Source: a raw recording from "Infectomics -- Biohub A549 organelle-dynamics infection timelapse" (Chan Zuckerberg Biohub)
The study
The archive films live human lung adenocarcinoma A549 cells carrying fluorescent reporters, uninfected or infected with a flavivirus, to follow organelles over time. This experiment has 30 fields labelled dengue virus, MOI 5, and 6 labelled uninfected.

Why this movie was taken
It is one field of many, from well C3, labelled dengue virus, MOI 5; nobody chose it for what it shows. Wells of row C look unlike row D whatever their label, so an unrecorded treatment is possible. Left: light-sheet fluorescence, green = SEC61B (endoplasmic reticulum), magenta = pAL40 (viral infection reporter). From general knowledge, not the record, such sensors are anchored in the endoplasmic reticulum and move into the nucleus once the viral protease cuts them. Right: label-free phase of the same field, one plane. 67 frames, 30 min apart, 3 to 36 h after infection (taking the archive's time as the first frame); 0.227 µm per pixel. Fluorescence is a projection that may not span the cells' whole depth, at gamma 0.7 and fixed contrast; bright parts can saturate. Bleaching, drift and focus are uncorrected.

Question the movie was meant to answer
Do the endoplasmic reticulum, the location of the infection reporter, and cell shape or number change during the recording, and if so when and in which cells?

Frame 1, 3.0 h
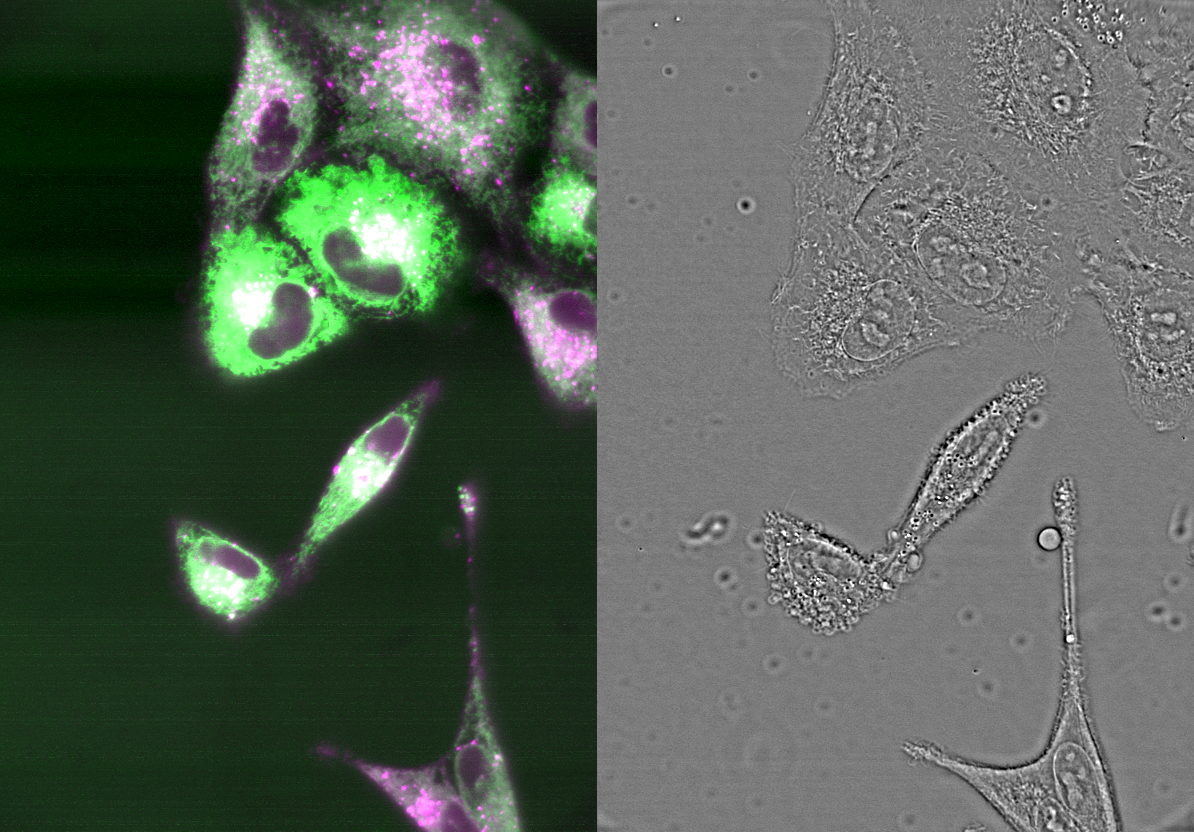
These A549 lung epithelial cells carry SEC61B, a subunit of the channel that feeds new proteins into the endoplasmic reticulum (ER), so its signal maps a network continuous with the nuclear envelope. Dengue virus depends on that membrane: in other work, its RNA is translated there into one polyprotein, partly cut by the viral protease NS2B-NS3, and replicates in pockets of remodelled ER. The pAL40 reporter should stay outside the nucleus until the protease releases it, so the experiment asks whether and when each cell crosses that point, and what happens to its ER and shape.

At 3 h, no cell shows clear nuclear reporter. Nuclei are darker than the surrounding cytoplasm, where pAL40 sits in a haze and many puncta, probably endolysosomes or reporter aggregates rather than ER alone. This fits a stage before much protease exists, but cannot show which cells are infected.

The cells already differ. Two neighbours hold abundant SEC61B beside indented, kidney-shaped nuclei, with both signals saturating in the indentation; high expression or prior stress could explain this as well as virus. Phase shows their thin lamellae spreading beyond the dense ER. Below them, two smaller, touching cells have granular, knobbly surfaces, perhaps stressed or incompletely spread, while another extends a long, thin process.

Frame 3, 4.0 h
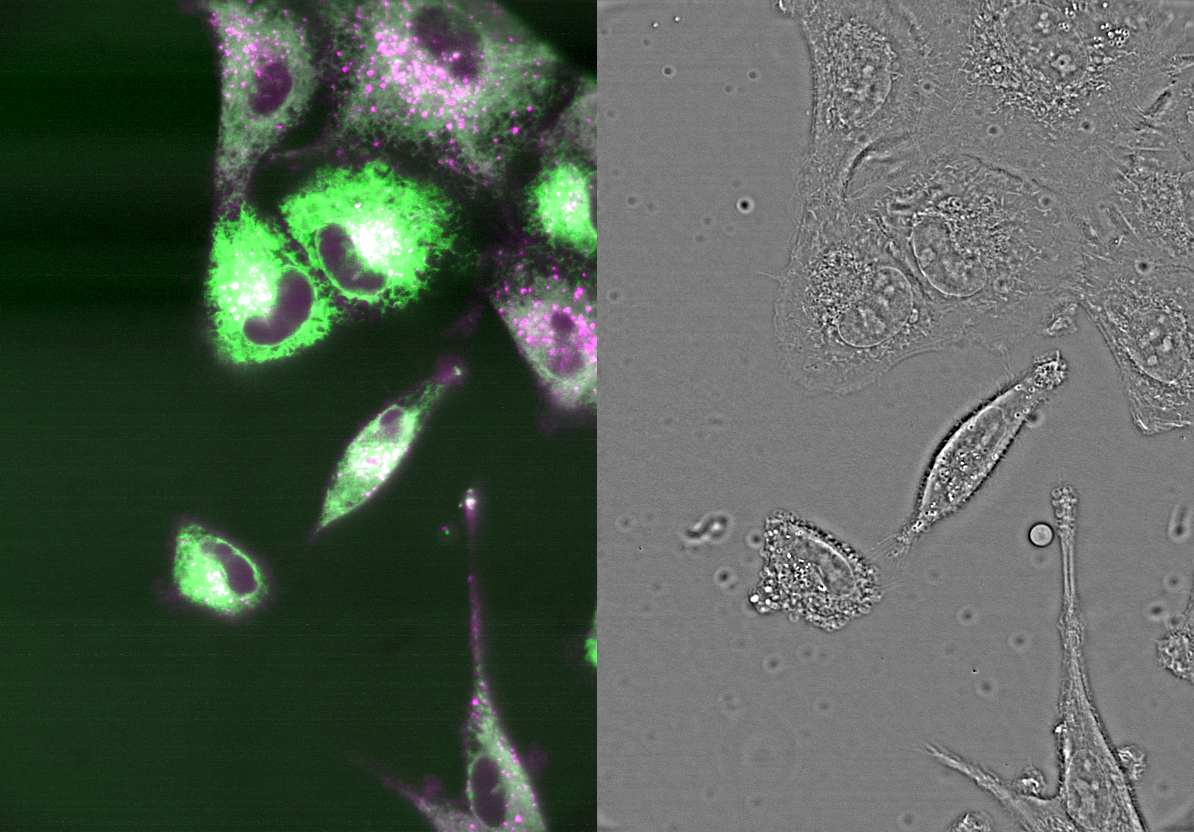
The cells are migrating and remodelling their edges, but none has yet shown viral protease activity: pAL40 still leaves the nuclei dark. The puncta over the nucleus of the cell beside the pair are discrete, so they probably lie above or below it in the projection.

The two small cells separate. They still touch at 3.5 h, but by 4 h the spindle-shaped one has pulled its tail free and advanced toward the larger group, probably by actin-driven protrusion in front and contraction behind. Its surface smooths by 3.5 h, whereas its former partner smooths partly and then becomes knobbly again. That favours reversible blebbing, driven by cortical contractility, over committed death.

In the SEC61B-rich pair, the peripheral ER opens from dense lobes into a lacier network with visible tubules. ER tubules normally extend and fuse along microtubules as cells spread, so this may be ordinary remodelling; a focus change could also contribute. Both nuclei remain indented around the dense perinuclear region.

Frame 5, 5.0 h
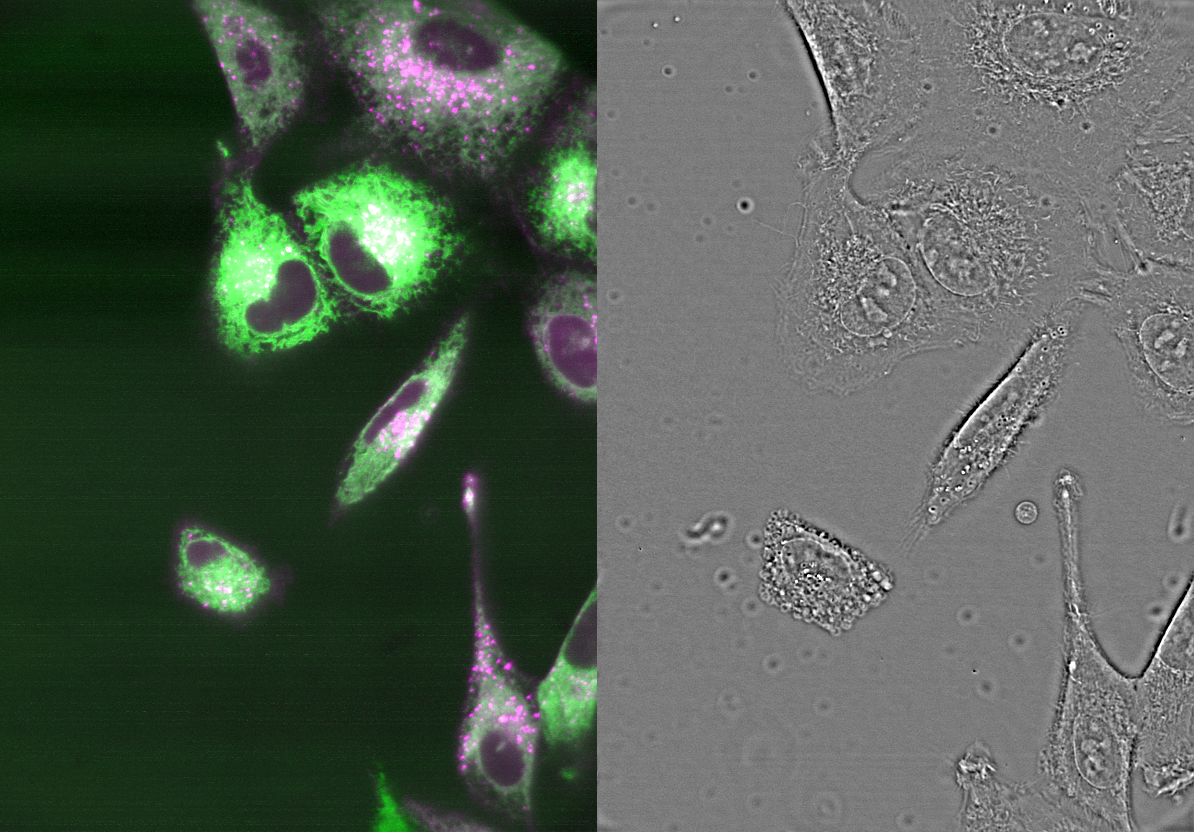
The cells keep migrating, and pAL40 gives no clear sign of protease release. At the field margin, the cell beside the SEC61B-rich pair now has a faint, patchy haze across its nucleus. This haze is not clearly above the cytoplasm and could be out-of-focus reporter, so it only marks a cell to follow.

The spindle-shaped cell changes its internal layout: its blunt front bulb is gone by 5 h, SEC61B-marked ER fills the tapered front, and pAL40 puncta gather beside the elongated nucleus. Motor transport toward the microtubule-organizing centre could produce this clustering. Its knobbly former partner moves its nucleus to the opposite side by 4.5 h, which suggests active repolarization and further argues against early death.

The long-process cell's body advances toward its process tip, while an incoming neighbour touches it by 4.5 h. The cell above the SEC61B-rich pair narrows and acquires a steep, concave edge, probably from contraction against its remaining attachments. The pair's peripheral ER remains lacy, supporting persistent remodelling.

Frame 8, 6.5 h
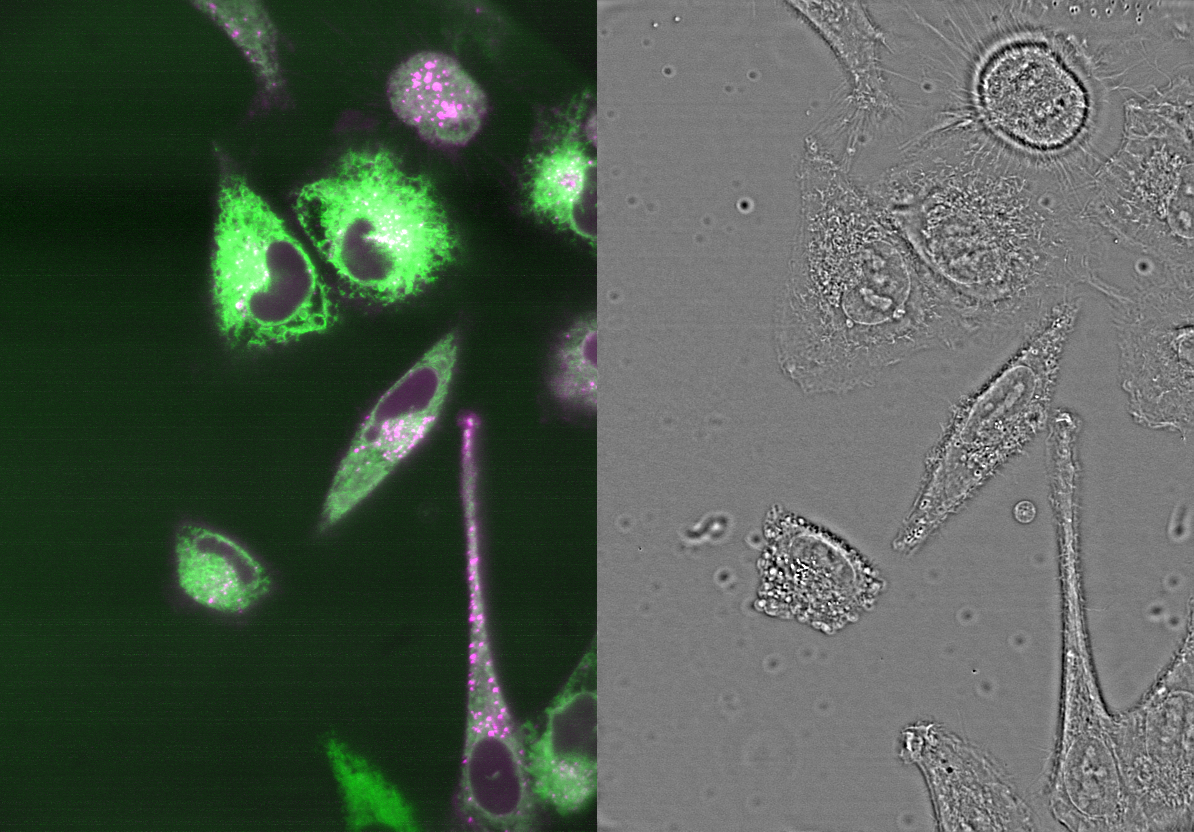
The large, flat cell above the SEC61B-rich pair abruptly rounds up between 6.0 and 6.5 h, most likely entering mitosis. It becomes a compact sphere, leaving radiating retraction fibres, the adhesive strands that often guide respreading after division. Its dark nuclear area is lost while pAL40 puncta spread across the cell, as expected if the nuclear envelope has broken down, so this is not evidence of protease cleavage. Chromosomes are not resolved, and detachment or early death remains possible; division or respreading would decide.

The margin cell's nucleus is dark again by 6.0 h, so its earlier haze was not lasting reporter entry. Other visible nuclei also exclude pAL40.

The long-process cell now stretches: its tip extends about 14 µm from 5.0 h, while its nucleus follows only until 5.5 h and then moves back about 9 µm by 6.5 h. pAL40 puncta spread along the process, probably by microtubule transport. In the pair's right-hand cell, dense ER indents the nucleus more deeply, suggesting local cytoskeletal or organelle pressure.

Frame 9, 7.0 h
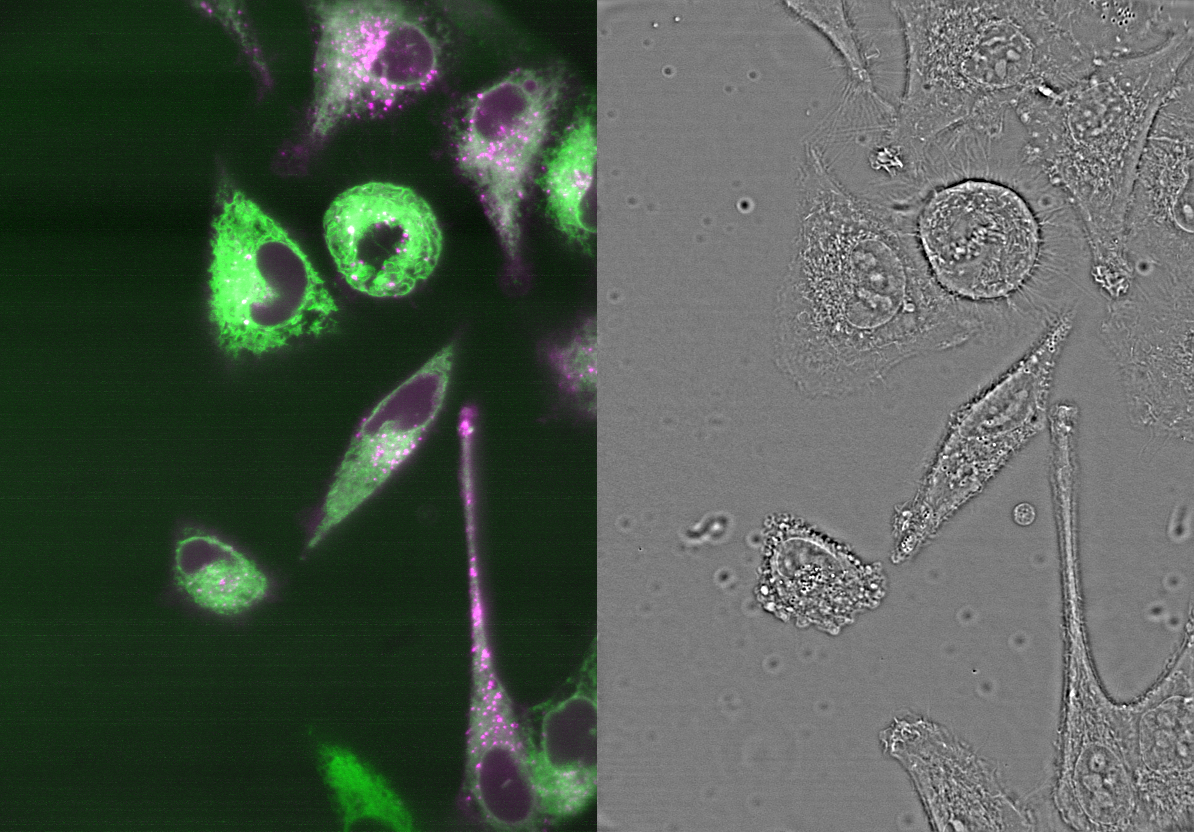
The upper rounded cell has very probably divided: in its place two spread cells flank its former position, sharing its weak SEC61B and abundant pAL40 puncta, as daughters would. Cytokinesis fell between frames, but two healthy-looking cells argue against detachment or death. Both have already rebuilt nuclei that exclude pAL40, and both are polarized, with knobbly tips that may be remnants of respreading. Reaching this state within 30 min is fast.

The right-hand SEC61B-rich cell now rounds up, probably in prometaphase or metaphase. Its smooth nuclear outline is gone, and SEC61B marks curved, layered ER pushed toward the cortex around an irregular clearing. In other mitotic cells, the spindle and chromosomes exclude ER this way; phase shows a textured central band, perhaps condensed chromosomes. pAL40 puncta border the clearing, with no nuclear accumulation. This ER reorganization is therefore better explained by mitosis than by virus. Its partner stays in interphase, its nucleus still indented.

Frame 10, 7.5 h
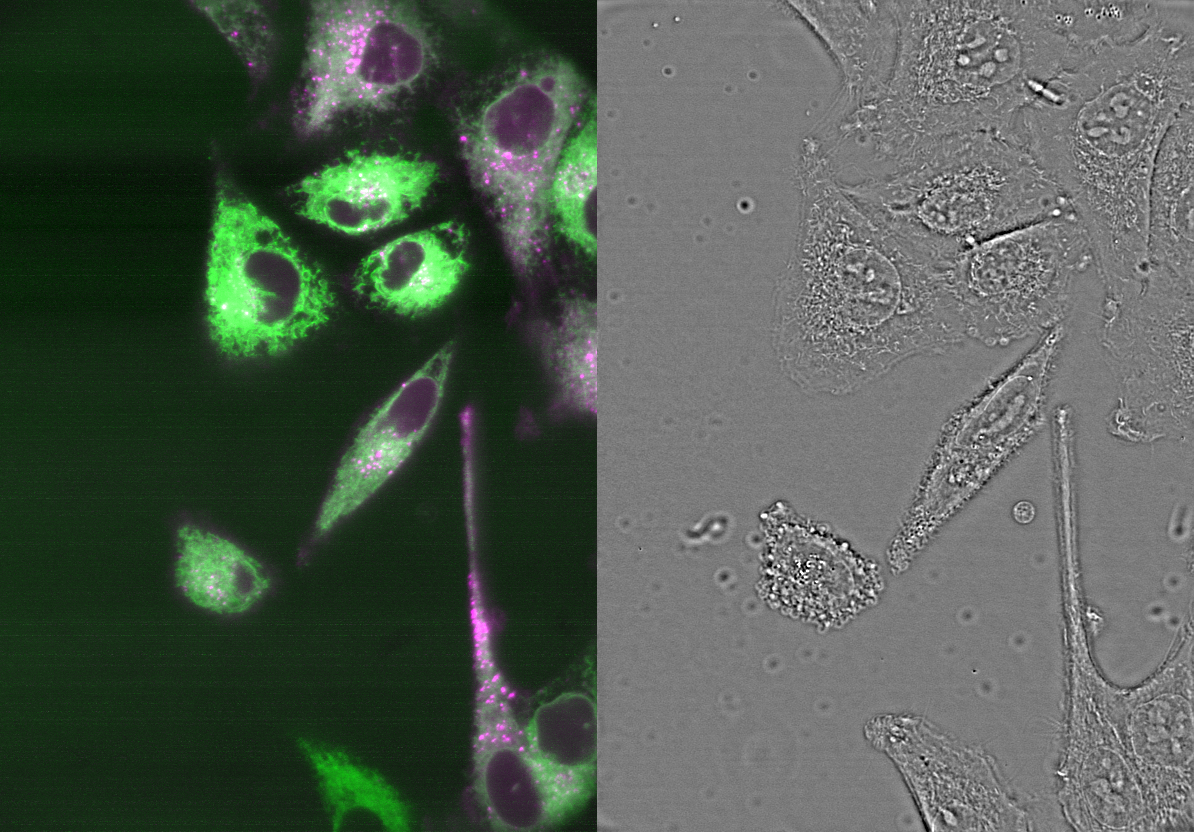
The rounded SEC61B-rich cell has completed mitosis, confirming the earlier reading: two smaller daughters now lie side by side, each with abundant SEC61B, so the ER was shared between them. Both have rebuilt a nucleus bounded by ER and extend lacy tubules into spreading lamellae. Their nuclei lie toward the sister, with dense ER and pAL40 puncta on the far side, filling the nuclear indentations. This mirrored layout suggests that the centrosomes remain near the former spindle poles. Division therefore explains this ER reorganization without invoking infection.

The earlier daughters flatten further and lose their knobbly tips, as expected if those were respreading remnants. A short refractile rod between them is probably the midbody, though debris is possible. Their nuclei hold a faint pAL40 haze but no accumulation above cytoplasm, so protease release remains undetected.

The undivided partner stays in interphase, with a finger of ER deepening its nuclear indentation. The knobbly cell's nucleus appears on its opposite side again, suggesting continued internal movement.

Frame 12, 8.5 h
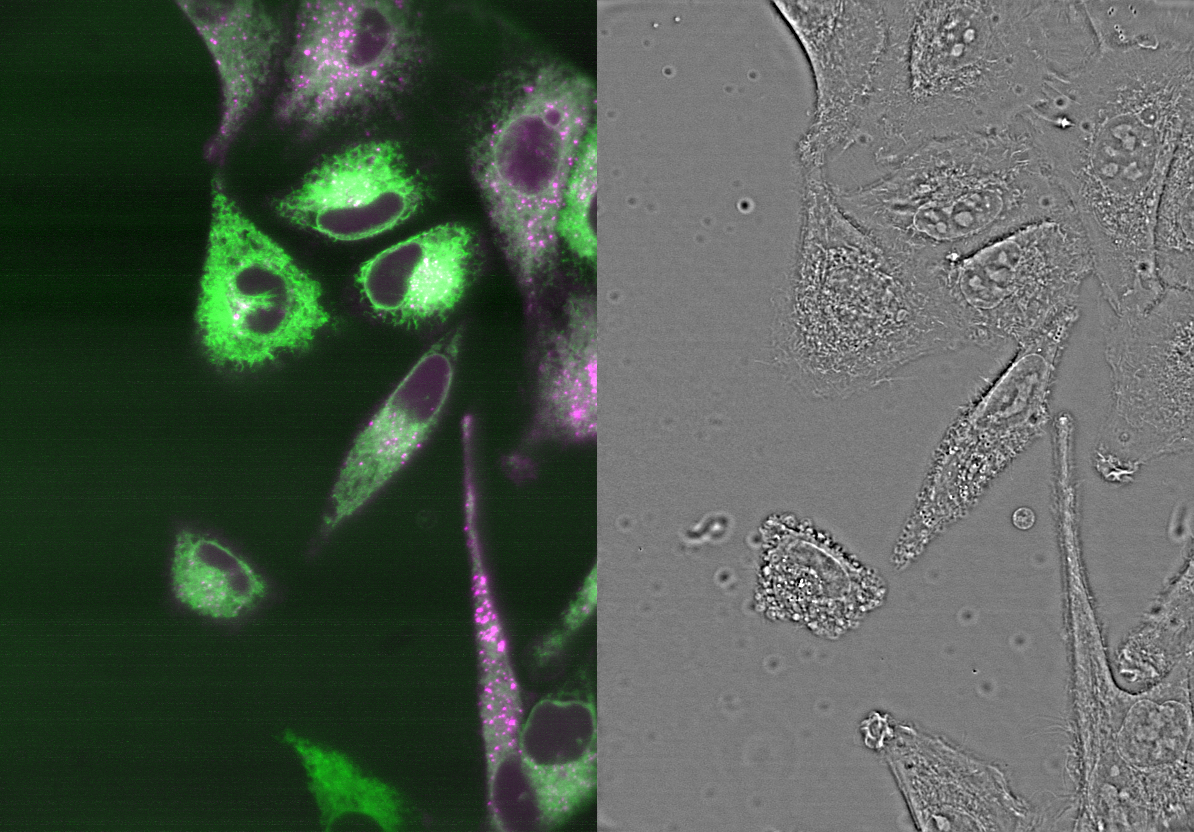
The SEC61B-rich daughters are settling into early interphase. Their small, lobed nuclei grow and smooth, mostly by 8.0 h, as expected when ER membrane expands the envelope and import resumes. Large nucleoli become distinct in phase, suggesting restarted ribosomal RNA synthesis. Dense ER stays opposite the sister, extending the mirrored layout.

In their undivided neighbour, the ER finger nearly bisects the nucleus by 8.5 h. Microtubule forces can fold the envelope before mitosis, but this indentation is hours old, so imminent division is only a guess.

The right-hand daughter of the earlier division keeps a small, SEC61B-rimmed body beside its nucleus, already there when the cell first respread at 7.0 h, with similar faint pAL40 haze. It is probably a micronucleus from a missegregated chromosome, though a vacuole is possible. The rod between these sisters shrinks to a bright speck, compatible with a midbody remnant.

The spindle cell's pAL40 puncta disperse, and a SEC61B-positive cell arrives beside the long-process group. No nucleus shows pAL40 clearly above cytoplasm, so protease release remains undetected.

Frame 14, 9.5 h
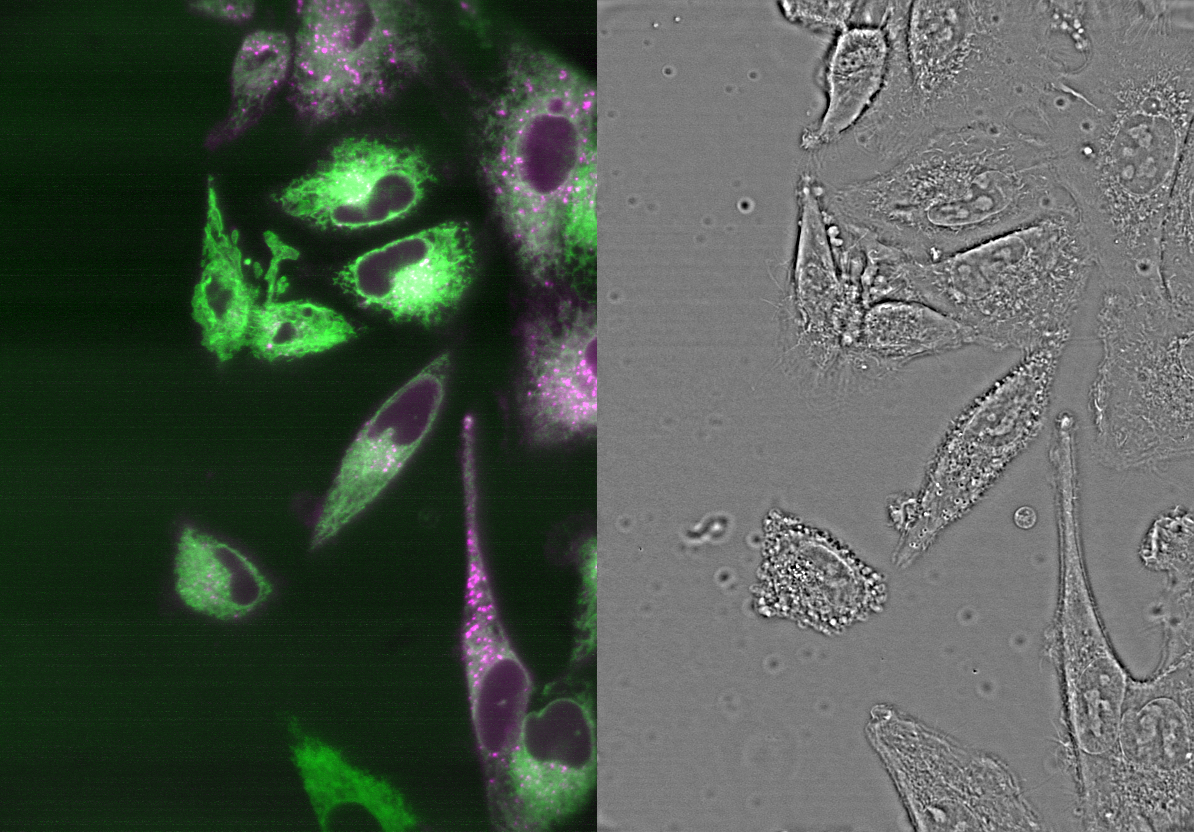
The undivided SEC61B-rich cell has now completed mitosis, supporting the earlier guess that its deep nuclear fold preceded division. At 9.0 h it is a sphere on retraction fibres, with SEC61B in concentric ER layers around a central clearing; by 9.5 h two small daughters are respreading. ER fills one daughter's tapered extension and a branched protrusion between the sisters, where phase shows blebs, probably from cortical contractility during cell separation and respreading. Their new nuclei are small and exclude pAL40.

The fold is not specific to mitosis, however: in the earlier daughters dense ER indents the nuclei again, recreating their mother's layout.

At the upper margin, the spread cell is replaced after 9.0 h by a compact cell with another at the field edge; division is likely, but retraction is possible. The long-process cell moves its nucleus toward its nearly stationary tip, mostly after 9.0 h, probably by actomyosin- or motor-driven nuclear transport. No nucleus yet shows pAL40 clearly above cytoplasm.

